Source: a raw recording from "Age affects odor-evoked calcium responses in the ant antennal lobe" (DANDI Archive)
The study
The authors image odour-evoked calcium signals in the antennal lobe of living clonal raider ants (Ooceraea biroi), about two weeks old (nurse-like) or two months old (forager-like), given general odorants, alarm pheromones or paraffin oil solvent.

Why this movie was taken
It is one of many recordings, collected to compare odour coding between ages, and was not chosen for what it shows. A 61-day-old worker (line B; ie1-DsRed, ObirOrco-QF2, 15xQUAS-GCaMP6s) receives 48% 4-methyl-3-heptanol, an alarm pheromone, triggered from 2.4 to 7.4 s. GCaMP6s reports calcium in Orco-positive olfactory sensory axons in the glomeruli. Right antennal lobe; up is lateral, right is anterior. Top: mean of 4 planes 25-70 µm deep; bottom: 85-130 µm. Left: fluorescence, contrast fixed per row. Right: dF/F against the first 3 volumes (dark grey no change, brighter a rise, black a fall). Two-photon, 40 volumes 1.21 s apart, 0 to 47.18 s; 0.385 µm per pixel. Only 8 of 33 planes are used, so some glomeruli are missed. Planes were rigidly aligned in x and y; depth motion and bleaching remain and can cause mottling, flicker or dimming.

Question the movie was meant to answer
Does calcium in the antennal lobe change when this odour is given, and if so where, when and for how long?

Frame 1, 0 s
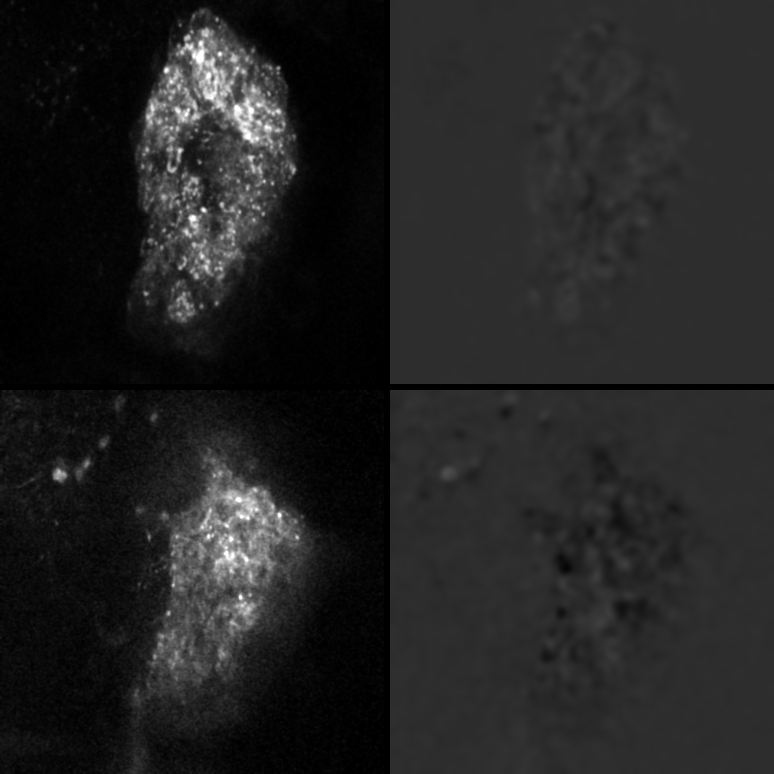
The antennal lobe is at rest before the odour, with Orco-positive sensory axons showing only their baseline GCaMP6s signal. These axons come from antennal neurons that each typically express one odorant receptor together with the co-receptor Orco. In insects generally, axons sharing a receptor converge on one glomerulus, where they synapse onto projection and local neurons. Odour opens the receptor–Orco channels, spikes travel to the terminals, and calcium enters there to drive transmitter release. GCaMP6s reports that presynaptic calcium, not the output of the projection neurons.

Labelled terminals pack the superficial lobe in bright, granular clusters around a darker core, which probably contains mostly unlabelled neurites. The deeper planes also hold dense terminals, though scattering blurs the borders between glomeruli. Resting brightness reflects axon density and reporter level as well as calcium, so it does not by itself mark active glomeruli.

The experiment asks which axons detect 4-methyl-3-heptanol; earlier work in this ant found that alarm pheromones activate only a few glomeruli. The superficial dF/F is nearly flat. The deeper planes show small, scattered dips and one faint bright spot posterolateral to the lobe, but this volume belongs to the baseline, so noise or slight motion is the likeliest cause.

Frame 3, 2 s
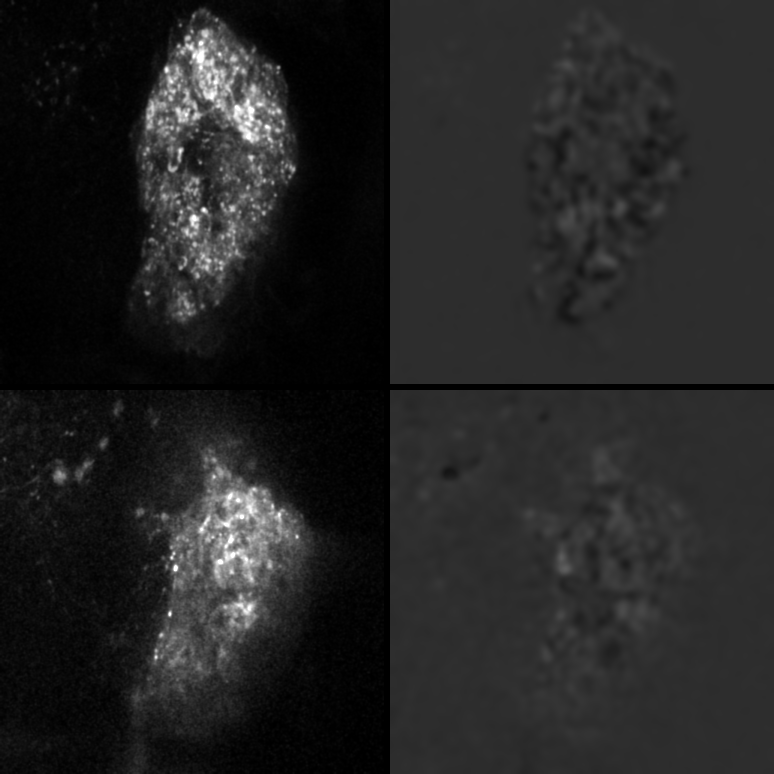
The sensory axons are still at rest, with no glomerulus showing an odour response. This volume coincides with the valve trigger, and the pheromone probably still has to travel through the tubing and diffuse into the antennal sensilla before any receptor–Orco channel opens.

In the deeper lobe, terminals along the posterior edge and a patch in the anterior half look slightly brighter, but these are largely the places that were dark at 0 s, while the bright spot posterolateral to the lobe has turned dark. This reversal is expected because all three volumes form the baseline, so a steady drift must appear with opposite signs at its two ends. Beaded processes on the posterior edge also look sharper, which suggests that the living brain moved slightly in depth rather than that calcium entered the terminals. The fine mottling across the superficial lobe follows no glomerular outline and sets the noise level a true response must exceed.

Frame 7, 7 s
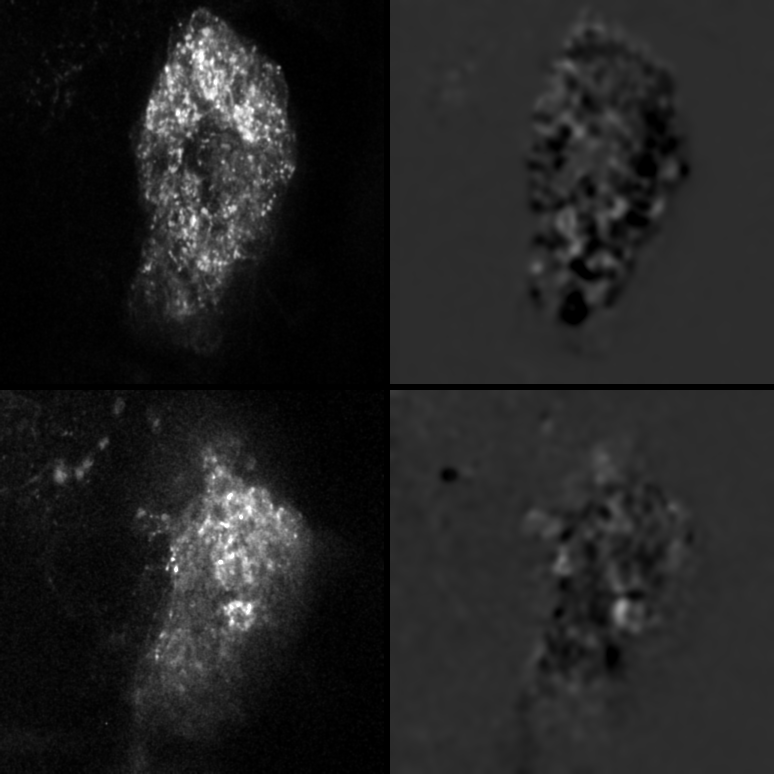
One receptor class probably begins to respond to 4-methyl-3-heptanol at the end of the pulse. From 4 to 6 s, while the valve was open, the deep axons changed little. By 7 s a compact, ring-like glomerulus near the middle of the deeper lobe jumps from about 10% to 45% above baseline in its posterior half, while the axons around it dim slightly. Opening of one kind of receptor–Orco channel, with spikes carrying calcium into terminals that converge on one glomerulus, would produce such a local rise. A delay of 4 to 5 s after the valve trigger is reasonable for odour transport: in another recording from this ant, isopropanol evoked its first rises, in different glomeruli, at about 6 to 7 s.

The brain also moves in this volume, because superficial terminals show interleaved rises and falls without glomerular outlines. The medial tip of the superficial lobe has been dimming since 2 to 4 s, before any response, so those terminals are probably leaving focus. Movement may sharpen the ring, but another pheromone trial in this ant raised the same glomerulus and the isopropanol trial did not, so a calcium response is the likelier reading.

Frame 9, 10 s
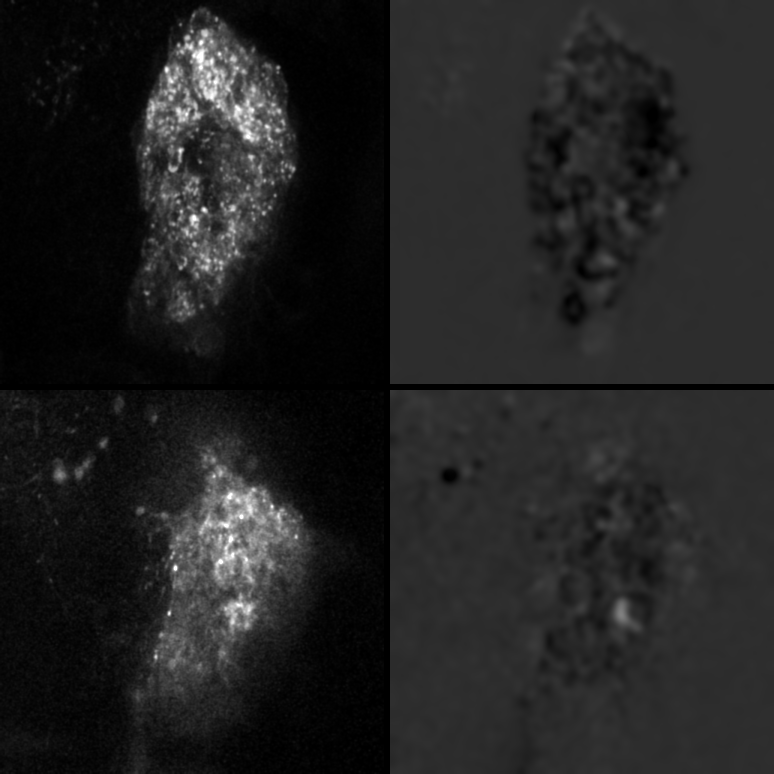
The responding terminals stay bright after the valve closes, while much of the movement around them subsides, as expected if calcium is still raised in one receptor class. The deep glomerulus is at least as bright at 8 s as at 7 s and remains about 35 to 40% above baseline at 10 s. The rise occupies the posterior half of the ring; its anterior half hardly changes, so unequal activation or a slight shift of the ring within the planes may shape it. Lingering odour, continued firing and slow calcium clearance with GCaMP6s decay could all outlast the pulse.

The superficial mottling fades to mild, uneven dimming, strongest anteriorly, and these terminals again resemble their baseline pattern. A rise that outlasts this brief jolt is hard to blame on the jolt itself, although the dark arc and ring at the superficial medial tip show that the brain has not returned exactly to its first depth. The superficial axons show no convincing glomerular rise, and lost focus or bleaching explains their dimming more simply than calcium falling in many receptor classes.

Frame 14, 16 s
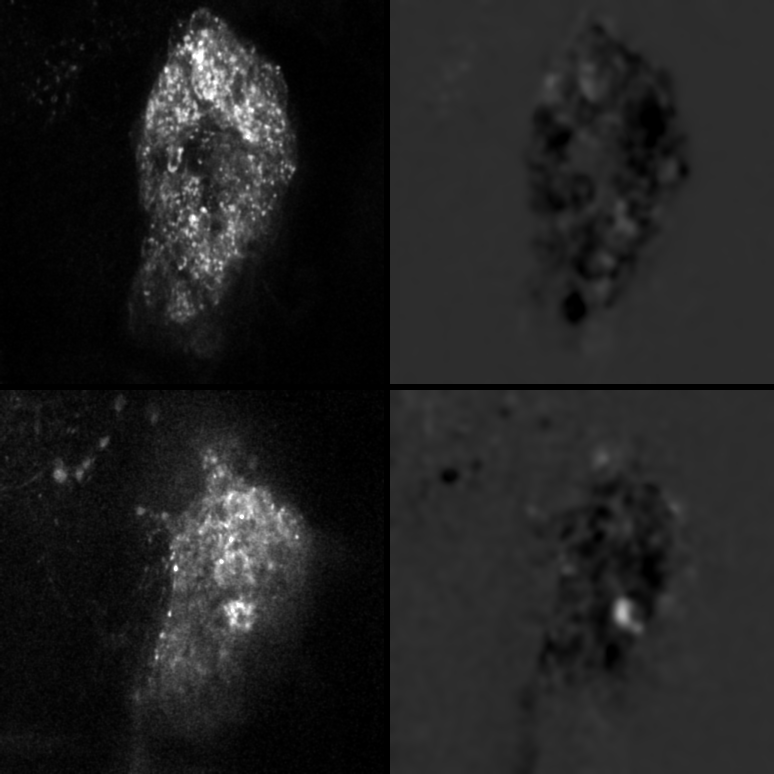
Calcium in the responding receptor class probably keeps building after the pulse. The deep glomerulus flickers at 12 to 13 s, then climbs by 16 s to about 60% above baseline, higher than during the odour, with the posterior part still strongest. Lingering pheromone on the antenna and continued firing could sustain it. In Drosophila, a 5 s odour evokes calcium signals lasting 40 to 90 s in sensory axon terminals, with release from internal stores adding a delayed component (PMC3226658), so a late rise is not by itself an artefact. Another pheromone trial in this ant also took about 10 s after valve closure to approach its maximum in this glomerulus.

The surrounding deep axons have dimmed by about 10%, most clearly just anterior and medial to the glomerulus, and the ring at the superficial medial tip fills in to a solid dark spot. Local inhibition of sensory terminals is conceivable, but this ant's deep axons also dimmed in the isopropanol trial, so drift and bleaching are likelier. A patch in the anteromedial superficial lobe has brightened since about 11 s; it did not rise in the other pheromone trial, which favours movement. The small lateral-tip patch also brightens, but it was already fluctuating before the odour.

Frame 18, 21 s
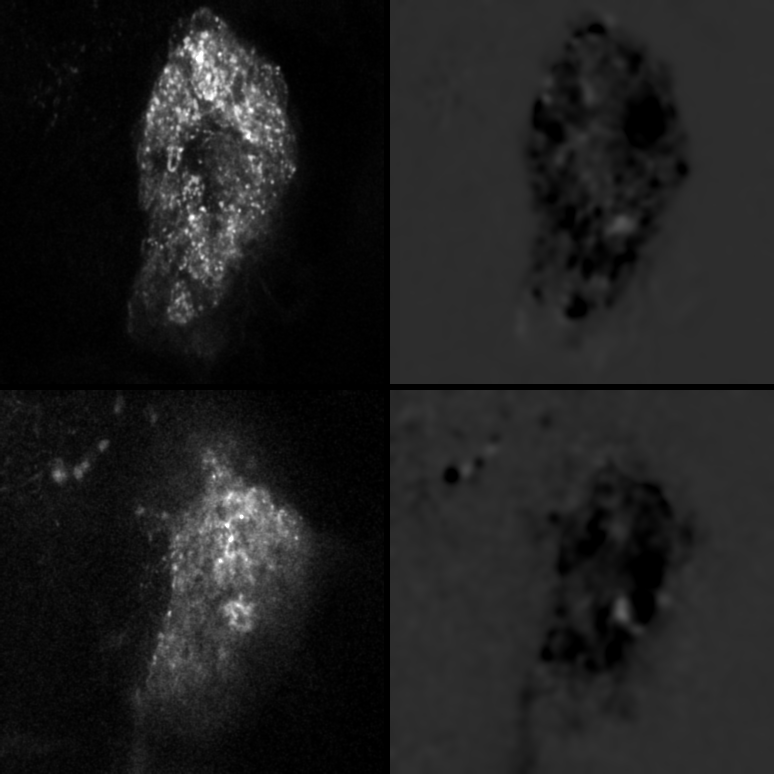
The brain shifts in depth between 19 and 21 s, and the responding glomerulus loses most of its visible rise in that single step. From 16 to 19 s its dF/F held at about 65 to 75%, the highest yet, so one receptor class probably still carried raised presynaptic calcium 9 to 12 s after the valve closed. At 21 s it falls to about 20%, with no gradual decay of the kind calcium clearance would give. The lateral-tip patch disappears, the beads along the posterior edge fade and dark areas spread through the deep axons, all within the same volume. Meanwhile, in the superficial lobe, terminals near the medial tip and beside the dark core resolve into crisper rings of boutons, as expected when different parts of these glomeruli come into focus.

A sudden end to firing in one receptor class could dim one glomerulus, but would not explain these changes elsewhere. The drop therefore probably follows brain position. It does not make the preceding plateau a movement effect, because that plateau was confined to one glomerulus while the axons around it dimmed. The broad dimming gives no clear evidence of presynaptic inhibition.

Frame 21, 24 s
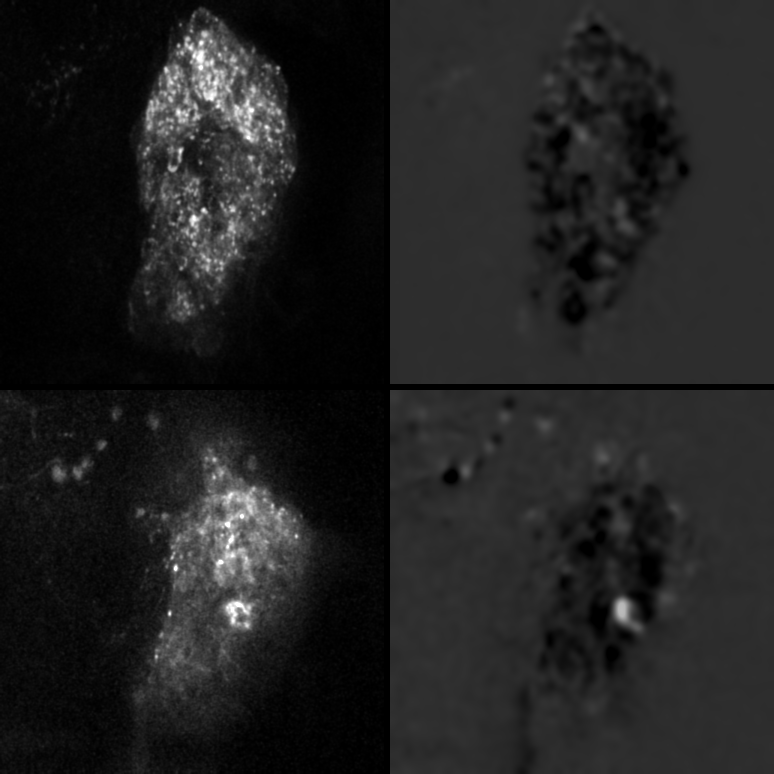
The responding terminals regain their brightness within one volume, at 22 s, and stay bright through 24 s, about 17 s after the valve closed. No new odour was delivered, so the brain has probably settled back in depth after a one-volume excursion, revealing calcium that had remained high. At 22 s the surrounding deep axons also lose some of their dimming. At 24 s the ring-like glomerulus is again about 70% above baseline, and bouton rings in the medial half of the superficial lobe blur, so small shifts continue.

The rise remains confined to one glomerulus, as activation of a single receptor class would predict. Its dark surroundings, strongest on the anterior flank, do not argue strongly against calcium: the deep anterior axons of this ant also darkened during the isopropanol trial, without any rise in this glomerulus. Shifting terminals probably change the apparent size and shape of the response, but a sustained pheromone response explains its place and persistence better than displacement alone. Lingering odour, continued firing and calcium released from internal stores could each maintain it; this recording cannot separate them.

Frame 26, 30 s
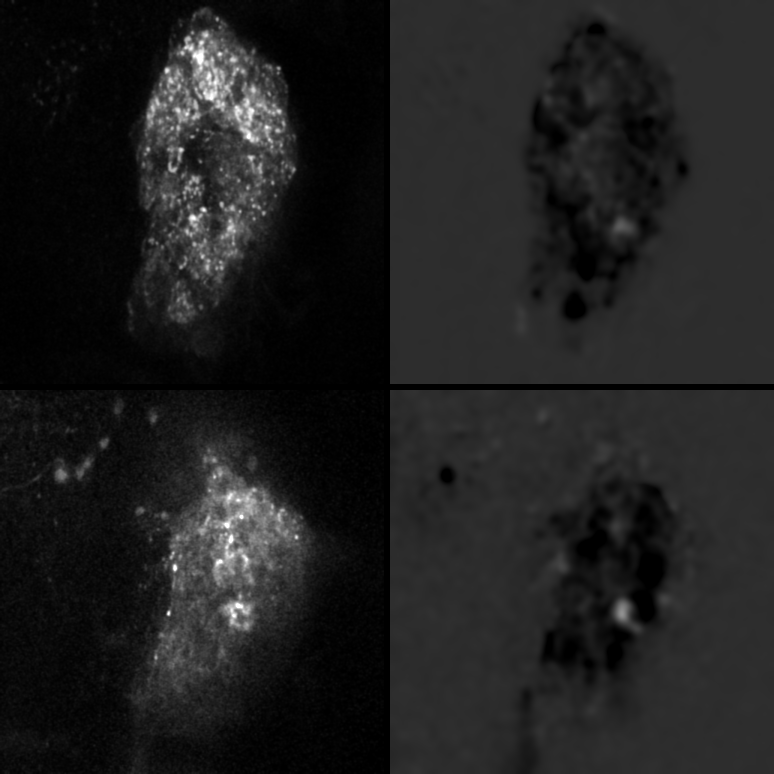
The responding glomerulus begins to lose its rise, 17 to 23 s after the valve closed, as expected if calcium is slowly clearing from one receptor class. Its dF/F stays near 60% to about 27 s, then weakens to about 40% and shrinks toward its posterior part by 30 s. GCaMP6s alone decays within seconds, so firing or calcium release must have continued long after the pulse. The same glomerulus also declined slowly in another pheromone trial in this ant, and fly sensory terminals can remain active for 40 to 90 s after a 5 s odour (PMC3226658).

Drift also shapes the signal. As the ring softens at 30 s, arcs of terminals just lateral to it come into focus, and superficial bouton rings beside the core sharpen again, as at 21 s, suggesting that the brain revisits a similar depth. The anteromedial superficial patch, above baseline since about 11 s, stays mildly bright. It fell when the brain moved at 7 s and brightened at 21 s while the deep glomerulus dropped, so movement is its likelier cause. The deep axons' wider darkening probably reflects lost focus and bleaching rather than inhibition.

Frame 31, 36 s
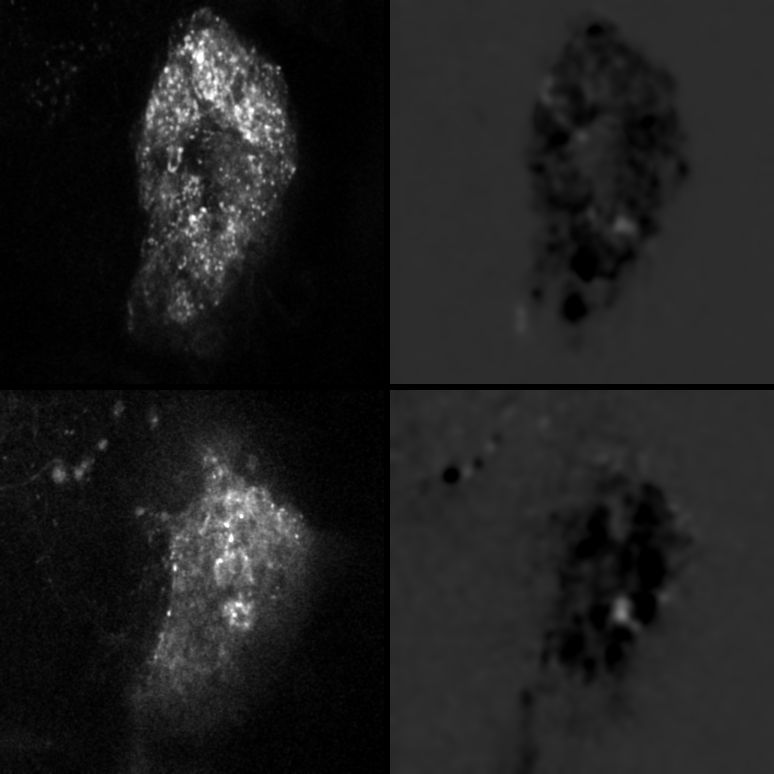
The responding glomerulus keeps a reduced rise 23 to 29 s after the valve closed, so its calcium has probably fallen from its peak without clearing. It dims at 31 s, rebounds at 33 s and by 36 s is about one third above baseline, a little below its level at 30 s. The 31 s dip came with another loss of deep detail, as at 21 s, so it was probably a brief depth shift rather than a pause in firing. Because surrounding axons have dimmed by about 16%, part of the apparent decline reflects bleaching or lost focus; relative to them, the glomerulus remains clearly raised.

Dark areas now lie on both the anterior and posterior sides of the glomerulus and continue to widen. Labelled structures posterolateral to the lobe carry paired dark and bright spots, as expected when tissue is displaced sideways. In the superficial lobe, the mild anteromedial patch and the dark medial tip persist. None of these late superficial changes follows the pulse or fills a clear glomerular outline.

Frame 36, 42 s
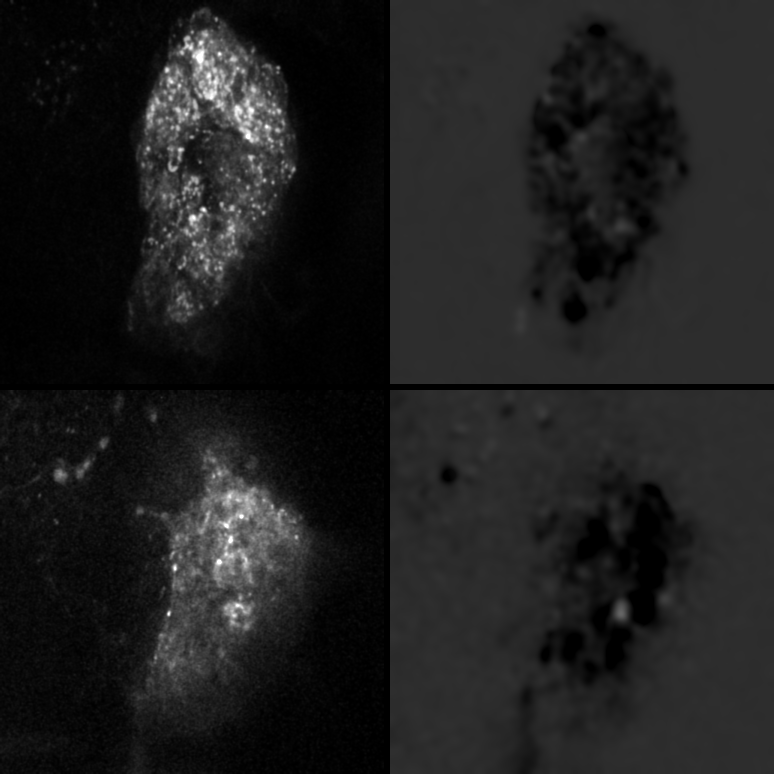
The responding glomerulus still holds a small rise 31 to 35 s after the valve closed, so sensory axons of one receptor class probably retain raised calcium late in the recording. It dips at 39 s and partly recovers at 40 s, within the movement-linked flicker seen earlier, and only its posterior part stays bright, about 20 to 30% above baseline. Sensory neurons usually adapt, so the waning is expected; pheromone lingering on the antenna or slow calcium release could support what remains. A small lasting offset in depth may add to it, and this recording cannot separate the two contributions.

The dark areas among the deep anterior axons join into a nearly continuous band. Such spreading dimming fits lost focus and bleaching better than presynaptic inhibition, since this ant's deep anterior axons also darkened late in its isopropanol trial. The superficial anteromedial patch fades from about 40 s, while the dark medial tip persists. In the sampled planes, no other glomerulus shows a convincing response to the pulse, although one could lie between them.

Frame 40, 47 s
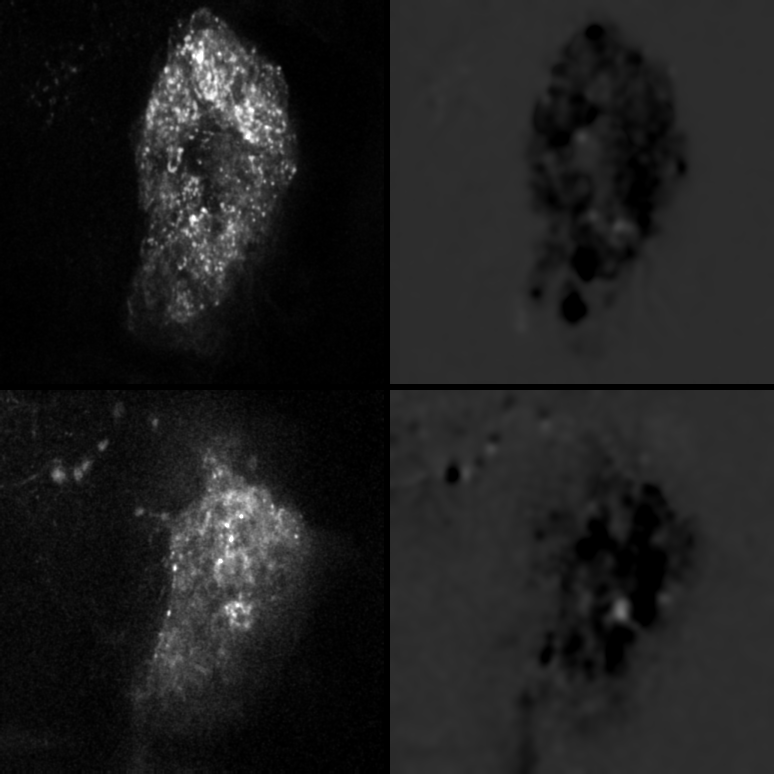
The recording ends before the responding glomerulus has recovered: calcium in one receptor class probably remains slightly raised about 40 s after the valve closed. The posterior part of the deep glomerulus holds about 25% above baseline through 47 s, roughly a third of its maximum, while other deep axons have lost about 18% of their signal. Such a long tail seems surprising for a 5 s pulse, but in another pheromone trial in this ant the same glomerulus was also still raised at 47 s. With isopropanol it finished below baseline. Repeatability and odour selectivity favour a pheromone response over movement alone.

Movement still distorts its time course. The labelled structures posterolateral to the lobe again show clear paired dark and bright spots at 47 s, as expected when processes shift sideways. The superficial anteromedial patch faintly returns, so its fading was only temporary. The dark band among the deep anterior axons loosens slightly after 44 s; bleaching alone would not readily reverse, so focus probably contributes. Solvent trials and longer recordings would show how much of the tail belongs to the pheromone.

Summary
Antennal sensory neurons that express an odorant receptor with Orco send axons to antennal-lobe glomeruli, where spikes admit calcium and trigger transmitter release. GCaMP6s reports this presynaptic calcium. At 0 to 2 s the axons were at rest, and through most of the pulse (2.4 to 7.4 s) they changed little. At 7 s one ring-like glomerulus near the middle of the deeper lobe brightened by about 45% in its posterior half. It climbed to 65 to 75% by 17 to 19 s, stayed high to about 27 s, weakened by 30 s and kept about 25% to 47 s. Single-volume dips at 21 and 31 s came with loss of focus across the deep lobe. This is probably a sustained pheromone response in one receptor class, distorted by movement. Other deep axons and the superficial lobe dimmed by about 17%, much as in an isopropanol trial in the same ant, which fits bleaching and drift.

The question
Probably yes. Calcium rises in one deep glomerulus from about 7 s, 4 to 5 s after the valve trigger, and outlasts the pulse by about 40 s. This movie alone cannot exclude displacement, because the onset coincides with movement. However, in a second pheromone trial in this ant the same glomerulus rose from about 6 to 8 s, peaked between 17 and 29 s and was still raised at 47 s. With isopropanol it showed no sustained rise; other glomeruli rose at 6 to 7 s and returned to baseline by about 22 s. In one of two other ants, a glomerulus at a similar position also rose for more than 30 s after the pheromone. Such durations are known elsewhere: fly sensory terminals can show 40 to 90 s calcium signals after a 5 s odour (PMC3226658). The sampled superficial axons show no convincing response, and the lateral-tip patch cannot be separated from movement. Neither weaker responses nor activity in the 25 unsampled planes can be excluded, and no solvent trial was compared.

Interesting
1. Terminals in several glomeruli form rings, clearest in the responding deep glomerulus. Sensory axons may favour the glomerular rim, leaving the centre to other neurites, as in some other insects. Moderate confidence; co-labelling sensory axons and projection neurons in fixed lobes would test it.

2. The response builds for about 10 s after the pulse and fades slowly. Pheromone lingering in the sensilla, continued firing or calcium release from internal stores in the terminals could each cause this. Moderate confidence that the long time course is real, low confidence in its cause; measuring odour at the antenna, recording sensillum spikes and blocking store release would separate them.

3. Rounded structures lie in a row posterolateral to the deep lobe, joined in places by a thin process. They could be varicosities of axons running outside the lobe, reporter-expressing cells or autofluorescent tissue. I am confident they are present but not what they are. Their paired dark and bright spots suggest displacement rather than activity. Orco immunostaining, tracing from the antenna and imaging ants without GCaMP would identify them.

